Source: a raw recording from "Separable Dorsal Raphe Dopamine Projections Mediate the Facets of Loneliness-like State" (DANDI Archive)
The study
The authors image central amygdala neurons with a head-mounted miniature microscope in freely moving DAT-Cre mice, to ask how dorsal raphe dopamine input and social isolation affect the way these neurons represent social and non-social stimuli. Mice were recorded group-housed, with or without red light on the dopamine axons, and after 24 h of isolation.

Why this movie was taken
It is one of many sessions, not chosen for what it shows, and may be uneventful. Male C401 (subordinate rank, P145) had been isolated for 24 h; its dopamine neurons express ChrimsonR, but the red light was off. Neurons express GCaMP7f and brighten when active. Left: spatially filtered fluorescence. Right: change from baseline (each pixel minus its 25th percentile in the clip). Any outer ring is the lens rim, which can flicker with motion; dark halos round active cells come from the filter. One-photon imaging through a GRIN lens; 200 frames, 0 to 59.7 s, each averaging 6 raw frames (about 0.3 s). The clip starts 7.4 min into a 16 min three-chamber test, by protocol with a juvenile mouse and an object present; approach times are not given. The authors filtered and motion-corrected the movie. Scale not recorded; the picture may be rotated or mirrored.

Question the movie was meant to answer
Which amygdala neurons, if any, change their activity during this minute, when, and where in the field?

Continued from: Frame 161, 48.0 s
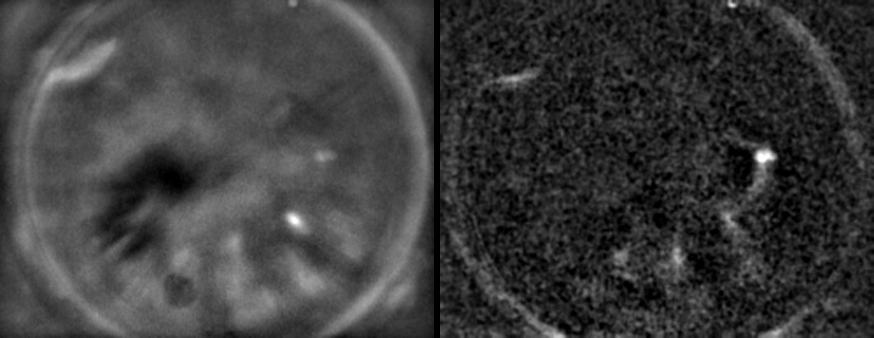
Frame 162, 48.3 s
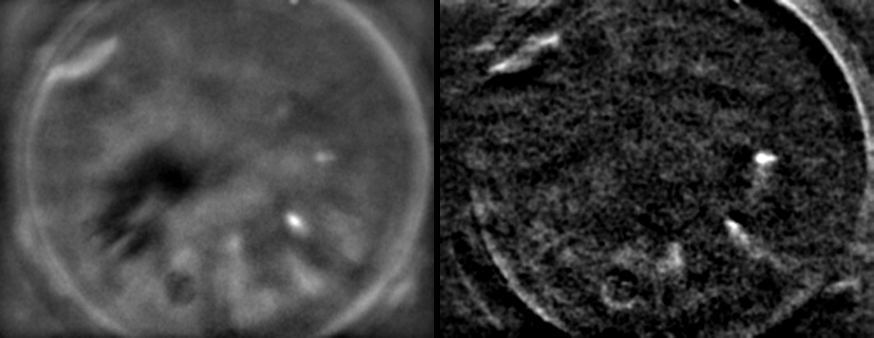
The neuron midway between the lens centre and rim is still loaded with calcium. Its soma stays strongly raised in almost the same place although the brain shifts sharply again, which further separates this signal from movement. In the filtered fluorescence it is as bright as at 48.0 s, so calcium entry still roughly balances clearance and no taper has begun.

The curved extension toward the compact source looks less continuous: its stretch next to the soma keeps its strength, while the farther part is slightly weaker. A slight change of focus during the shift could do this, so my reading of it as a dendrite remains only a possibility.

The cell between the compact source and the round shadow keeps a clear patch through the shift, consistent with calcium from its 47.7 s response. The patch beside the shadow is still raised but now borders a movement-related ring, and the compact source's brighter, dark-flanked streak is mainly displacement.

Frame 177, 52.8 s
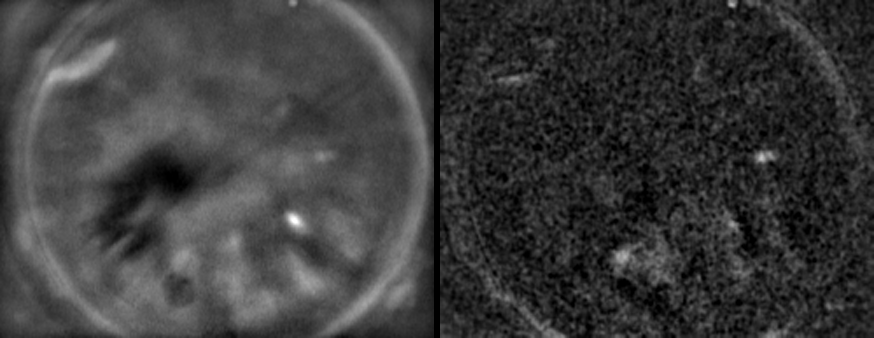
The neuron midway between the lens centre and rim is winding down. Its soma dims gradually from 48.6 s and at 52.8 s still holds about half its peak, a steady course through both strong and slight rim displacement. A half-decay of about 4 s is slow for GCaMP7f after one burst, so firing probably tapers rather than stops, or a large calcium load clears slowly. The extension fades sooner: by 50.4 s the stretch next to the soma has almost gone, while the soma keeps more than half its signal. Faster clearance in a thin dendrite fits, though a focus change could contribute.

A neuron beside the round shadow probably fires. Its patch, raised at 49.2 s and weaker by 50.4 to 51.3 s, rises again at 51.6 s and is compact and brightest at 52.2 to 52.8 s with the tissue fairly steady. The adjoining elongated cell holds its signal to about 49.5 s and then declines to a diffuse remainder, completing its 47.7 s response.

A faint patch in the opposite half recurs in place from 50.4 to 52.2 s, where a spot was raised around 27 to 33 s, perhaps a weakly active deep cell. The compact source's dark-flanked signals remain mainly movement.

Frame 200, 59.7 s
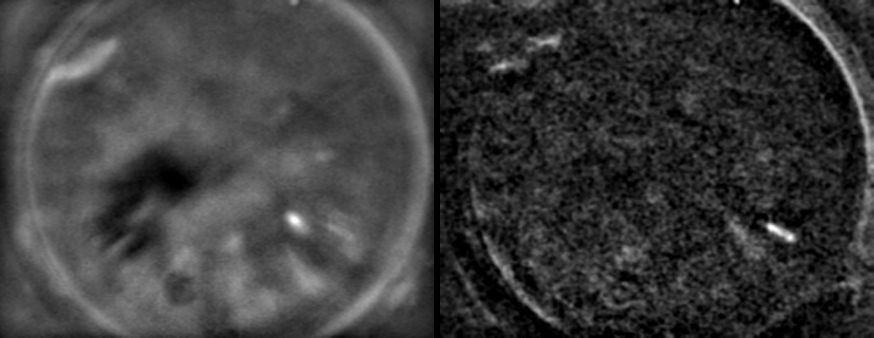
A neuron or neurite between the compact source and the nearest rim fires one of the strongest transients of the clip. It is not distinct at 55.2 s, a trace at 55.5 s, clear by 55.8 s and near its peak from 56.7 to 57.6 s; it then declines from 57.9 s to about half by 59.7 s. It keeps its place and rod shape while the rim displacement changes direction, and it also stands out in the filtered fluorescence, so calcium explains it far better than movement. A rise over about a second and a signal lasting over 3 s suggest a burst followed by continued spiking or slow clearance. Its sharp, narrow outline suggests a dendrite or elongated soma near focus. It lies apart from the softer cell seen at 45.9 s, though one could be a process of the other.

The neuron midway between lens centre and rim fades from about half its peak to a trace by 59.7 s, completing its long decay without a new burst. The patch beside the round shadow fades slowly and is still distinct at 54.9 to 56.1 s, weaker only near the end. The cell just lens-centre of the source brightens briefly at 53.1 to 53.4 s, but the source's dark-flanked shift there leaves this unproven. The source's other changes remain mainly movement.

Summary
Central amygdala neurons, mostly GABAergic, integrate threat, reward and social signals. When they spike, calcium enters and GCaMP7f brightens quickly, then dims as calcium is cleared. In this isolated mouse, with dopamine axons unstimulated, about ten sites changed, mostly in the half of the field around the compact source and at different times, with no field-wide activation.

Two neurons, one beside the persistently bright compact source and one farther off on the same side, away from the nearest rim, rose slightly together at 2.1 s and strongly at about 4.5 s, fading by 8 to 9 s. They then stayed quiet. A compact cell just lens-centre of the source fired repeatedly, from 12.0, 18.6, 27.0 and 32.1 s, the last with a tail past 40 s. A cell between the source and round shadow was raised at the start and peaked again near 10.8, 41.5 and 47.7 s. A soft cell beside the source was active at 14 to 17 s, and one near the lens centre from 21.9 s. A neuron midway between lens centre and rim rose from 46.5 s, stayed high to about 48.6 s and decayed to a trace by 59.7 s. A cell beside the shadow was probably active from 45 s, most around 52 s. A rod-shaped neuron or neurite rose from 55.8 s and was at half its peak by 59.7 s. Brain movement produced most of the compact source's changes.

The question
The movie answers this largely. Convincing changes come from the pair (4.5 s), the cell just lens-centre of the source (12.0, 27.0 and 32.1 s, probably also 18.6 s), the cell between source and round shadow (10.8, 41.5 and 47.7 s), the neuron midway between lens centre and rim (46.5 s onward), and the rod between the source and the nearest rim (55.8 s onward). Each held its place while the tissue shifted or settled. Probable ones are the soft cell beside the source (14 to 17 s), the cell near the lens centre (21.9 to 24 s), the cell beside the shadow (around 52 s) and one nearer the rim, at the same site at 19.5 to 20.4 and 45.6 to 46.5 s. Weaker patches are unresolved. Without approach times, no response can be called social.

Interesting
1. Several transients outlast the roughly one-second decay expected after a few spikes; the 46.5 s soma took about 4 s to halve and over 10 s to fade to a trace. Similar slow fades, with half-decays of about 4 to 13 s, occur in the brightest cells of a group-housed mouse from the same dataset, so they are not peculiar to isolation. Tapering spiking or slow calcium clearance could explain them. I am fairly sure of the long decay, not its cause. Combined GCaMP imaging and patch recording in slices would separate them.

2. Parts of neurons may signal separately from somata: a curved extension had almost gone by 50.4 s while its soma kept over half its signal, and the late transient was rod-shaped. These may be dendrites, but my confidence is moderate at best, since blur or focus could mimic this. Two-photon imaging of sparsely labelled cells would test it.

3. The compact source stayed the brightest object throughout, with possible calcium rises near 15 to 17 s and 42 s that exceed what similar movement gives elsewhere. Its core is at the display limit in the filtered view, so modest changes could be hidden. It could be a tonically active, overexpressing or unhealthy cell, or non-neuronal autofluorescence. Excitation near GCaMP's calcium-insensitive wavelength, followed by histology, could help distinguish these.

